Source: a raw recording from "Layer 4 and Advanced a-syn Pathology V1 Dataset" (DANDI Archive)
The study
Alpha-synuclein preformed fibrils, which seed Lewy-like aggregates, were injected into mouse primary visual cortex (V1), and neuronal calcium was imaged there in living mice months later. The collection follows layer 4 activity at 3-6 months after injection and, in another mouse line, an advanced stage of pathology.

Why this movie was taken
It is one of many runs, here a visual stimulation run labelled DG (read as drifting gratings), 4 months after injection, in a live Scnn1a-Cre:GCaMP8s mouse. The file does not say whether this mouse got fibrils or was a control. Two-photon imaging of GCaMP8s, targeted mainly to layer 4 excitatory neurons; it brightens when they fire and does not label aggregates. Left: fluorescence, fixed contrast. Right: same field, dF/F above each pixel's 30th percentile in this clip, 0% (black) to +150% (white); fine speckle is noise and embossed edges are tissue motion. The clip is a 59.6 s excerpt (raw frames 452-1051 of 1500, taken at 10 Hz), 4 raw frames averaged per frame, so 0.4 s apart. Frames were rigidly aligned and smoothed; bleaching was not corrected. Stimulus times are not stored; the scale is not recorded; the picture may be rotated or mirrored.

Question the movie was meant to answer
Which labelled cells in V1 change their calcium signal during a visual stimulation run, when, and are the changes shared between cells?

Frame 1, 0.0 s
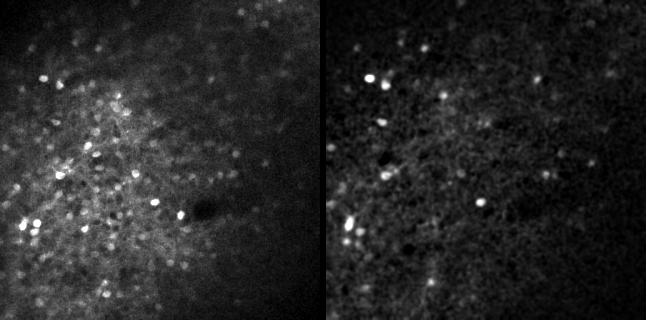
The labelled cells are mainly excitatory neurons of layer 4, the main thalamic input layer of V1. The visual thalamus drives them, they excite one another and pass the signal on to layer 2/3, and local inhibition keeps firing sparse. Each spike opens voltage-gated calcium channels, and GCaMP8s binds the calcium that enters, so brightness reports recent firing, outlasting the spikes by some hundreds of milliseconds. Gratings should recruit subsets of cells by orientation and direction; running and arousal can shift many together. The study asks whether seeded alpha-synuclein pathology alters this activity, but this mouse's treatment is unknown and aggregates are invisible here.

At this moment activity is sparse. Roughly a dozen or more scattered somata stand well above their own baselines, including a small cluster and isolated cells among silent neighbours, while the neuropil between them is only weakly raised. Resting brightness is a poor guide: the bright neuron beside the large dark gap, probably a blood vessel, shows almost no dF/F rise, so it may simply hold more indicator or stay steadily active. Two soma-sized spots lie below baseline, perhaps cells more active later. One frame cannot separate grating responses from spontaneous firing.

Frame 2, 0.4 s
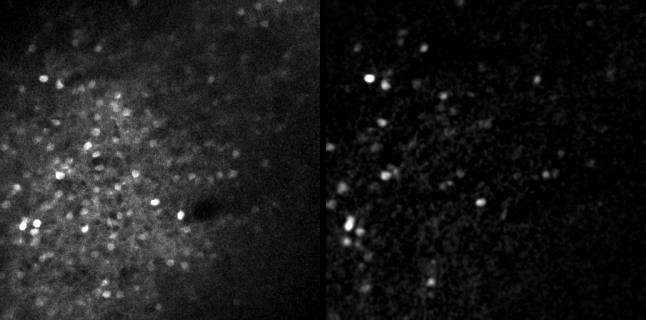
The same sparse set of neurons stays active while the diffuse signal between them falls. Nearly every soma raised at the first moment is still raised, including the strongest cell and the elongated pair in the small cluster. Several are slightly dimmer, as expected if firing is easing and bound calcium is clearing, though continued spiking at a lower rate would look similar. One soma near the cluster, at the edge of the field, stands out more clearly than before and may be gaining activity as the others fade.

The neuropil, a mix of dendrites, axons and out-of-focus cells, drops toward baseline across much of the field. A shared input to many processes may have ebbed, but the fine tissue texture also changes, so a small shift in focus could account for part of the drop. The two spots read earlier as sitting below baseline no longer stand out from their surroundings, so calling them later-active cells remains a guess. No new group of cells has been recruited, so there is no sign of a grating onset here.

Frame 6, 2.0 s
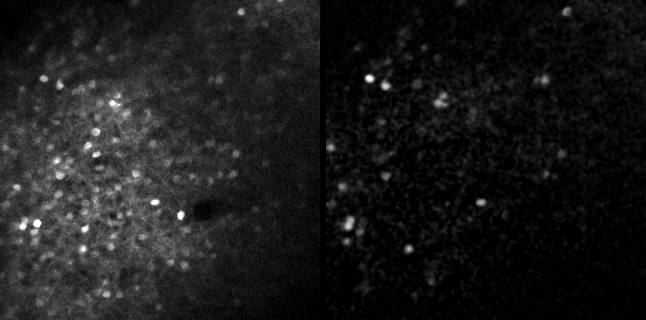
The active population is turning over: some neurons fall quiet while a few others begin to fire, so the number of active cells changes little. Several initially active somata decay steadily over about a second, consistent with calcium clearing after firing slows. The strongest cell, its neighbour and the cell near the dark gap stay raised, which suggests continued spiking. The elongated pair dims only partly.

New activity arrives in steps. A tight group in the upper part of the densely labelled region brightens from about 1.2 s, as does a soma beside one that is fading. An isolated lower cell, one of the two that sat below baseline at the start, switches on at about 1.6 s, and one far away near the field's edge joins with it; both strengthen by 2.0 s. Neuropil is lowest at 0.8 s, then partly recovers. A change of grating or direction could swap ensembles like this, but the staggered starts fit spontaneous firing too. The edge soma by the cluster dips at 0.8 s but is back at its earlier level by 1.2 s, so it is probably still firing.

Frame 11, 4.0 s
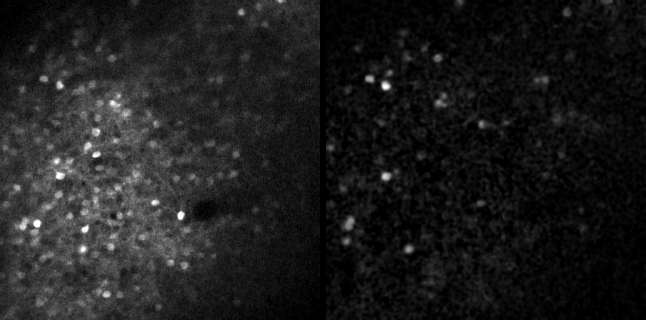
Turnover continues one cell at a time, with neighbouring neurons following different time courses. The strongest cell of the earlier frames fades over the whole 2 s while the neuron beside it climbs, overtakes it by 2.8 s and is only slightly weaker at 4.0 s. The two share local neuropil but evidently not the same drive, as expected in mouse V1, where adjacent neurons often prefer different orientations.

The cell near the dark gap, the far-edge cell and the elongated pair also decline. These losses take seconds, whereas GCaMP8s in mouse V1 falls by half in roughly 0.1-0.2 s once a visual response ends (PMC10060165), so firing is probably tapering rather than stopping.

Some of the apparent recruits are neurons firing a second time. A soma above the strong pair emerges at about 2.8 s, a mid-field neuron strengthens from 3.2 s, and another to its upper right appears at 3.6 s; all three were raised at 0.0 s and had faded since. The same cells returning within 4 s could reflect a recurring drive or bursts separated by pauses. The isolated lower cell stays raised. Diffuse neuropil changes little, so no field-wide input or grating onset is evident, although selective grating responses remain possible.

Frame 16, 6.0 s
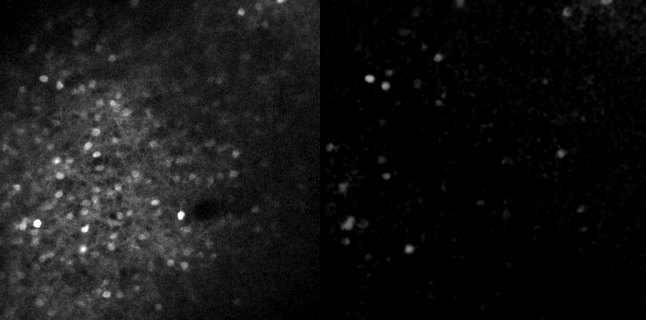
The network passes through a lull and then partly reactivates in local patches. From 4.0 to 4.8 s the neuropil falls to or below baseline across the field, and most active somata dim with it. The mid-field neuron is nearly gone by 4.8 s, and a strong left-side cell fades by 5.2 s. Shared excitation or arousal probably ebbed: resting somata keep their contrast while the diffuse signal around them drops by about a tenth, so loss of focus or a dimmer image is an unlikely cause.

The lull is not uniform. The isolated lower cell stays active throughout, and in the strong pair one neuron declines steadily while its neighbour holds, leading by 5.6 s. This again suggests separate drives.

At 5.6 s the elongated pair brightens together with the neuropil around it, and a soma in the sparsely labelled region, active earlier and dim during the lull, brightens again, strengthening by 6.0 s. The far-edge cell recovers, and neuropil near it is raised at 6.0 s. This could be local input, perhaps grating-related, but with no stimulus times spontaneous activity remains equally possible.

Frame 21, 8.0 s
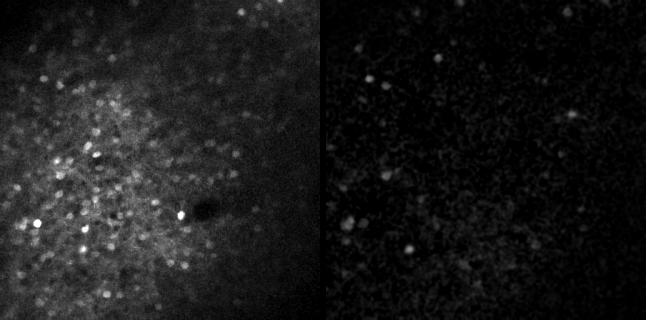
The network comes out of its lull through a broad but weak rise in background activity, while individual neurons keep their own timing. From 6.4 to 6.8 s the neuropil climbs from below baseline to around or just above it across much of the field, and by 8.0 s it is most raised in the lower part of the densely labelled region. Many small inputs or subthreshold-scale shared drive could do this without driving many cells to fire, and few somata join. The resting tissue keeps the same pattern, so a focus change is unlikely.

The strong pair now decays together, unlike before, so their drives may briefly align. The soma in the sparsely labelled region fades while another above it emerges by 7.6 s and strengthens, another one-for-one exchange. A lower-left neuron rises and falls within about 1 s, peaking at 6.8 s, consistent with a short burst. A left-side cell dips, then recovers by 7.6 s. The isolated lower cell and elongated pair persist, weakening slightly. Nothing resembles a synchronous grating onset.

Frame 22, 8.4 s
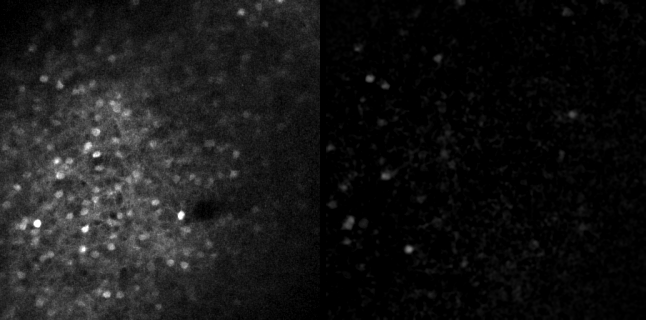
The background activity ebbs again while nearly the same set of neurons stays active. Neuropil in the lower part of the densely labelled region, the most raised area at 8.0 s, falls back toward baseline within 0.4 s. Many processes probably lost a shared input together, since the resting tissue pattern does not change between the two moments. The recovery from the lull was therefore brief.

Most active somata dim modestly alongside. The strong pair continues its joint decline, and the recently emerged soma in the sparsely labelled region weakens, as does the far-edge cell. Their calcium is probably clearing as firing slows. The isolated lower cell loses little, so it is probably still spiking, and the elongated pair remains clearly raised. A faint, diffuse patch in mid-field is too weak to call a recruited cell. Widespread dimming without replacements argues against a new grating response here.

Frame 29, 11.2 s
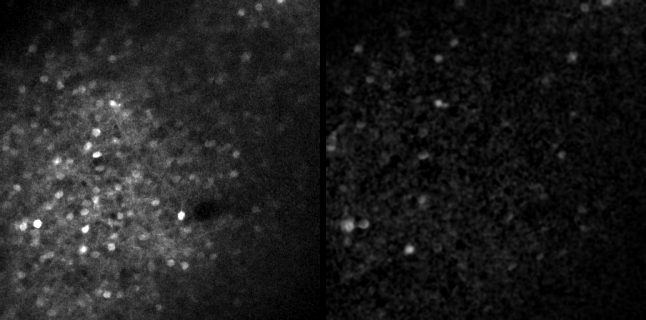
The network now shows its first clearly shared activation. Activity keeps ebbing until 9.2 s, when neuropil is at or below baseline and only a few somata stay raised. By 9.6 s, neuropil rises across most of the field and several separated neurons brighten together: a pair at the top of the densely labelled region, a mid-field neuron, and a soma in the sparsely labelled region. Most strengthen by 10.4 s and persist, suggesting continued spiking. The isolated lower cell, active almost throughout, also brightens.

Recruitment is selective. The strong pair keeps fading, and the left-side cell, nearly gone by 9.2 s, does not recover. The top pair had fired in the first 4 s and now returns, so part of this group is re-engaged rather than new. A grating change could produce the swap, as could running or arousal. The resting tissue stays in register through the rise, so a focus change is a poor explanation for it. The elongated pair brightens again, together with the round soma beside it, which had already been faintly raised at 6.8-8.0 s; neighbours in this cluster may share some input.

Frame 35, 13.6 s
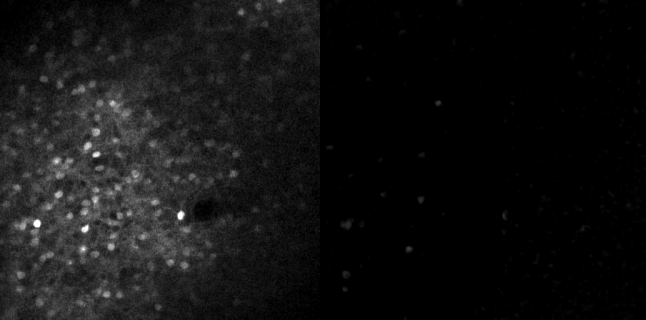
The shared activation does not last: the raised neurons dim together while the signal between them sinks below baseline over nearly the whole field. Most of the fall comes between 11.6 and 12.8 s. Calcium is probably clearing as firing slows in the elongated pair at the far left, the round soma beside it and the isolated lower cell, all of which remain detectable but weak.

A population-wide quieting fits best. The diffuse signal drops by about a fifth, in the sparsely labelled region too, yet resting somata lose only about 5% of their brightness over their surroundings, and the tissue pattern and the dark gap keep their form. Dimmer illumination or blood absorption would weaken resting cells as much, and a focus change would alter the pattern. Neuropil calcium in mouse V1 is known to fluctuate coherently over hundreds of micrometres and with brain state (PMC5519560), so a drop in arousal or in shared input is a plausible cause. Out-of-focus cells falling silent would add to it.

Two mid-field somata hold on longest. One peaks at 11.6 s and both then fade over about 1-2 s, probably after genuine spiking. A lower-left soma stands out weakly at 13.6 s once the neuropil around it has sunk.

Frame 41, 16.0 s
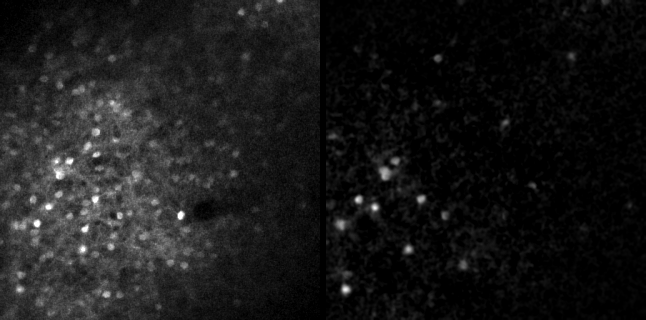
A selective group of neurons now fires within the same second or so, the best-supported shared activation so far. The field is still below baseline at 14.0 s. By 14.4 s the neuropil jumps to around baseline nearly everywhere, including the sparsely labelled region, and it peaks near 15.2 s. The resting tissue pattern stays the same across this step, so it probably reports shared input returning to many processes, not the plane coming back into focus.

Somata then join in order, about two dozen starting between 14.4 and 15.2 s. Several left and lower cells rise first, and the isolated lower cell, active for most of the time since 1.6 s, strengthens with them. A tight cluster in the densely labelled region emerges at 14.8 s and is strong by 15.2 s, while a soma to its lower left peaks later, at about 15.6 s. By 16.0 s the neuropil has fallen again, yet most of these somata stay bright, so they are probably still spiking. At the lower-left edge, one neuron far outshines the neighbour just above it.

A few cells in the sparsely labelled region take part weakly and fade sooner. A grating that suits this subset, local recurrent excitation or an arousal change could each drive it.

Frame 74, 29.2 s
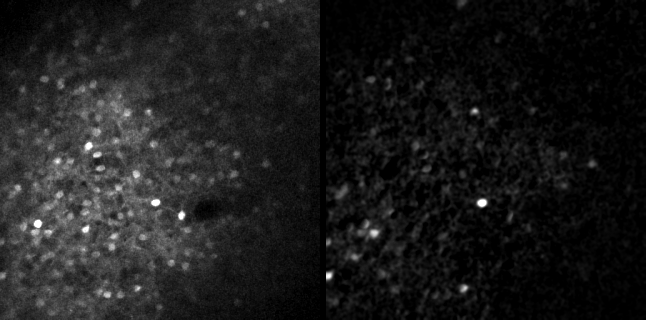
A small, widely scattered ensemble replaces the group of 16.0 s and stays active for many seconds. The earlier cluster and its companions are gone or barely above baseline by 20.8 s. Meanwhile a soma between the dense region and the dark gap begins to rise at about 17.6 s, jumps at 19.6 s, and from about 22.8 s sits at the display ceiling. A left-edge cell rises in step with it from about 18 s. Two lower-left somata, one near the bottom, one in the upper dense region and a far soma in the sparse region follow in stages, most of them strong by 22.4 s.

These cells are still raised together at 29.2 s, far longer than GCaMP8s needs to decay, so they are probably firing repeatedly. A sustained grating that suits them, shared recurrent excitation or a slow change of state could hold them up. Several are invisible against the neuropil when quiet, as expected for an indicator that is dim at low calcium, so their appearance does not by itself mean that the plane moved. The bright neuron beside the gap keeps its shape and resting somata keep their contrast; only a slight change in the tissue pattern leaves a small depth change possible.

Neuropil rises at 17.6, 19.6, 24.0 and 27.2 s without a matching change of ensemble, so diffuse signal and individual somata again vary separately.

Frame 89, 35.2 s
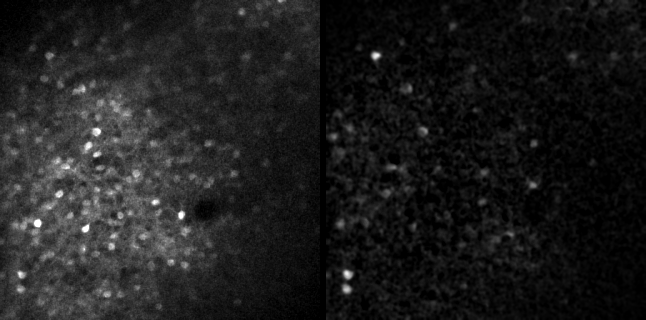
The long-lasting ensemble switches off almost together and a different set of neurons takes over. The strong soma near the dark gap, held at or near the display ceiling since about 23 s, dims from 32.0 s and is down to roughly a quarter of its peak by 33.2 s. It stays visible in place while the bright neuron beside the gap barely changes, so firing has probably slowed and calcium is clearing. The left-edge cell, the lower-left somata, the cell near the bottom and the far soma in the sparse region fall over the same 1-2 s, some after a last strengthening at 30.8-31.2 s. Losing a shared drive explains this better than separate fading would.

Replacements arrive in steps. The lower cell of a lower-left pair starts at 32.0 s, while the old group is fading, and is bright by 33.2 s despite a neuropil trough. Its upper neighbour and an isolated upper-left soma follow by 34.4 s. All three outlast the next neuropil fall at 35.2 s, which suggests continued spiking. A switch of grating could produce this handover, as could spontaneous turnover. The neuropil swings up at 32.0 s and down at 33.2 s while resting somata change little, so it probably reports shared activity, though a small change of plane at 32 s is not excluded.

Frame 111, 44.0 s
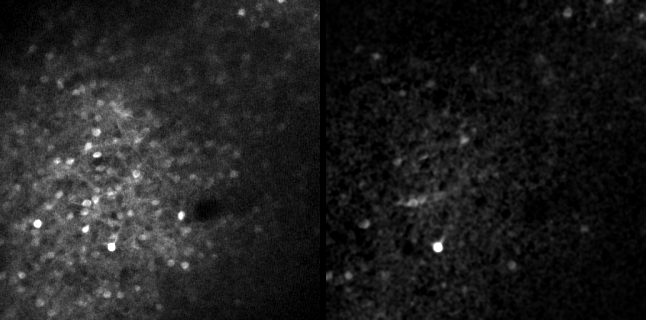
The ensemble that took over near 34 s first gains members and then winds down, after which one neuron fires strongly. By 36.8 s the lower-left pair and the isolated upper-left soma are joined by several scattered cells. At about 37.6 s a soma just above the dark gap roughly quadruples its rise within one frame, and another in the sparse region brightens, as do a few cells below the gap. Most weaken by 39.6 s, while the pair holds.

The field then goes quiet. Neuropil falls below baseline by 40.4 s and stays down until 41.6 s, while resting somata keep most of their contrast and the tissue pattern holds, as in the trough near 13 s; a network-wide lull fits better than a change of focus or brightness. Neuropil returns at 42.0 s, but the pair and upper-left soma are weaker, so their firing has probably slowed.

Between 42.4 and 42.8 s a lower mid-field soma, barely raised before, reaches the display ceiling, and it is still there at 44.0 s. A thin process beside it, probably its dendrite, brightens too, as back-propagating spikes could cause. An oblique streak above it at 44.0 s contains two bright soma-sized bodies, so it may be adjoining cells with their processes. A grating could suit the strongly firing cell, but spontaneous bursting remains possible.

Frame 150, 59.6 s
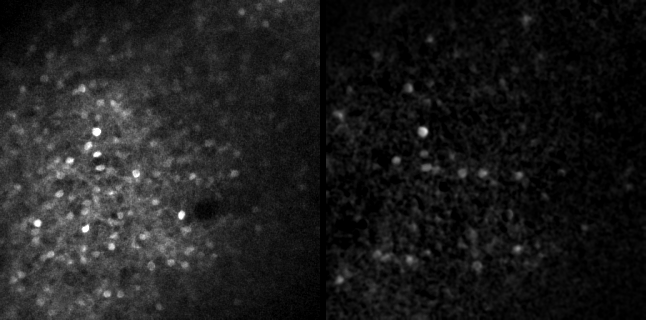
The network goes through the broadest shared activation of the movie, then falls back to sparse firing. It starts at 44.4-45.6 s, when neuropil climbs across the field and about 30-40 somata are raised, the number depending on how much surrounding signal is subtracted. The resting tissue stays in register, so this is probably real shared firing. Two cells, one in the lower-left and one in the far cluster, flare within about 1 s and fade over the next few, while others are held. The streak of 44.0 s resolves into two adjoining somata that stay strong to 50.0 s, and a soma to their upper left climbs to the display ceiling by 50.4 s.

From 50.4 to 52.4 s the tissue is displaced: many soma-sized spots go dark, the image blurs and resting somata lose contrast. The adjoining pair and the strongly firing neuron dim at 50.4 s and are bright again by 52.8-53.2 s, so they mostly left the plane. Yet several other somata first seen bright here, below the gap and in mid-field, stay raised at 54.4 s, after the neuropil has sunk, so they were probably firing. Running or arousal could explain both movement and broad activation; a grating remains possible.

Most then dim gradually to 57.6 s, including the neuron that fired strongly at 44.0 s. A soma in the upper dense region appears faintly then and is strong by 58.8 s, alongside a brief neuropil rise, and a few cells below and beside it brighten by 59.6 s: sparse recruitment again.

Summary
Layer 4 neurons, the main labelled cells, receive visual thalamic input and excite one another, while inhibition keeps firing sparse; GCaMP8s reports the calcium that spikes admit. Here small sets of neurons fired in turn on top of a diffuse neuropil signal that rose and fell across the field. At least a dozen cells were active at 0.0 s, then membership changed cell by cell, several cells firing again within 4 s. Quiet spells came near 4.8, 9.2, 13, 20.8 and 41 s. Groups brightened together near 9.6 s and at 14.4-15.2 s. A scattered ensemble of about eight cells, including the neuron near the dark gap, rose between about 18 and 22 s and switched off together at 32-33 s, and a different set took over. A lower mid-field neuron switched on within 0.4 s at about 42.6 s, stayed at or near the display ceiling for about 6 s, then faded by about 57 s. The broadest activation began at 44.4-45.6 s and lasted, with changing members, to about 54 s; the tissue was displaced at 50.4-52.4 s. Sparse recruitment resumed by 59.6 s.

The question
Partly. The movie shows which cells change and when: scattered layer 4 neurons, mostly in the densely labelled region, with bouts from about 1 s to more than 10 s. Most pairs of cells are almost uncorrelated, and neighbours can differ: the strong pair reversed its ranking between 0.0 and 4.0 s. Some changes are shared. The number of active cells varies more over time than it would if each cell kept its own bouts but at random times, and sharing is best supported at 14.4-16.0 s, in the ensemble of 18-32 s, at 44.4-46 s and at 52.8-54.4 s. The field-wide neuropil swings are probably mostly real shared calcium: resting somata keep their contrast and pattern through them, unlike during the displacement at 50.4-52.4 s, and similar swings occur in another recording of this mouse and, smaller, in another animal. Without stimulus times, it cannot show which changes were grating responses; arousal and running compete. It cannot address pathology, since the treatment is unknown.

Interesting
1. Some neurons show very long bouts. The kymograph shows the lower mid-field neuron near baseline for 42 s, then a steep onset and a plateau. Sustained drive, or altered excitability or calcium clearance, could cause this. I am fairly confident of the event, not its cause. Stimulus-aligned repeats, spike recording and comparison with controls would test it.

2. The neuron near the dark gap belongs to an ensemble of about eight cells spread across the field, from the left edge to the sparse region, which shared one time course for over 10 s. They may share tuning, input or mutual excitation. Confidence in the co-activity is good and in its cause low; the bout happened once, and a slight change in the tissue pattern over the same period leaves a small depth shift possible. Correlations over the full run, with depth tracking, would test this.

3. The neuron beside the gap stayed bright with little dF/F change throughout. Tonic firing, raised resting calcium or excess indicator could explain it. The steadiness is clear, the cause unknown. Cell-attached recording, indicator-level measurement and later aggregate staining would separate these.

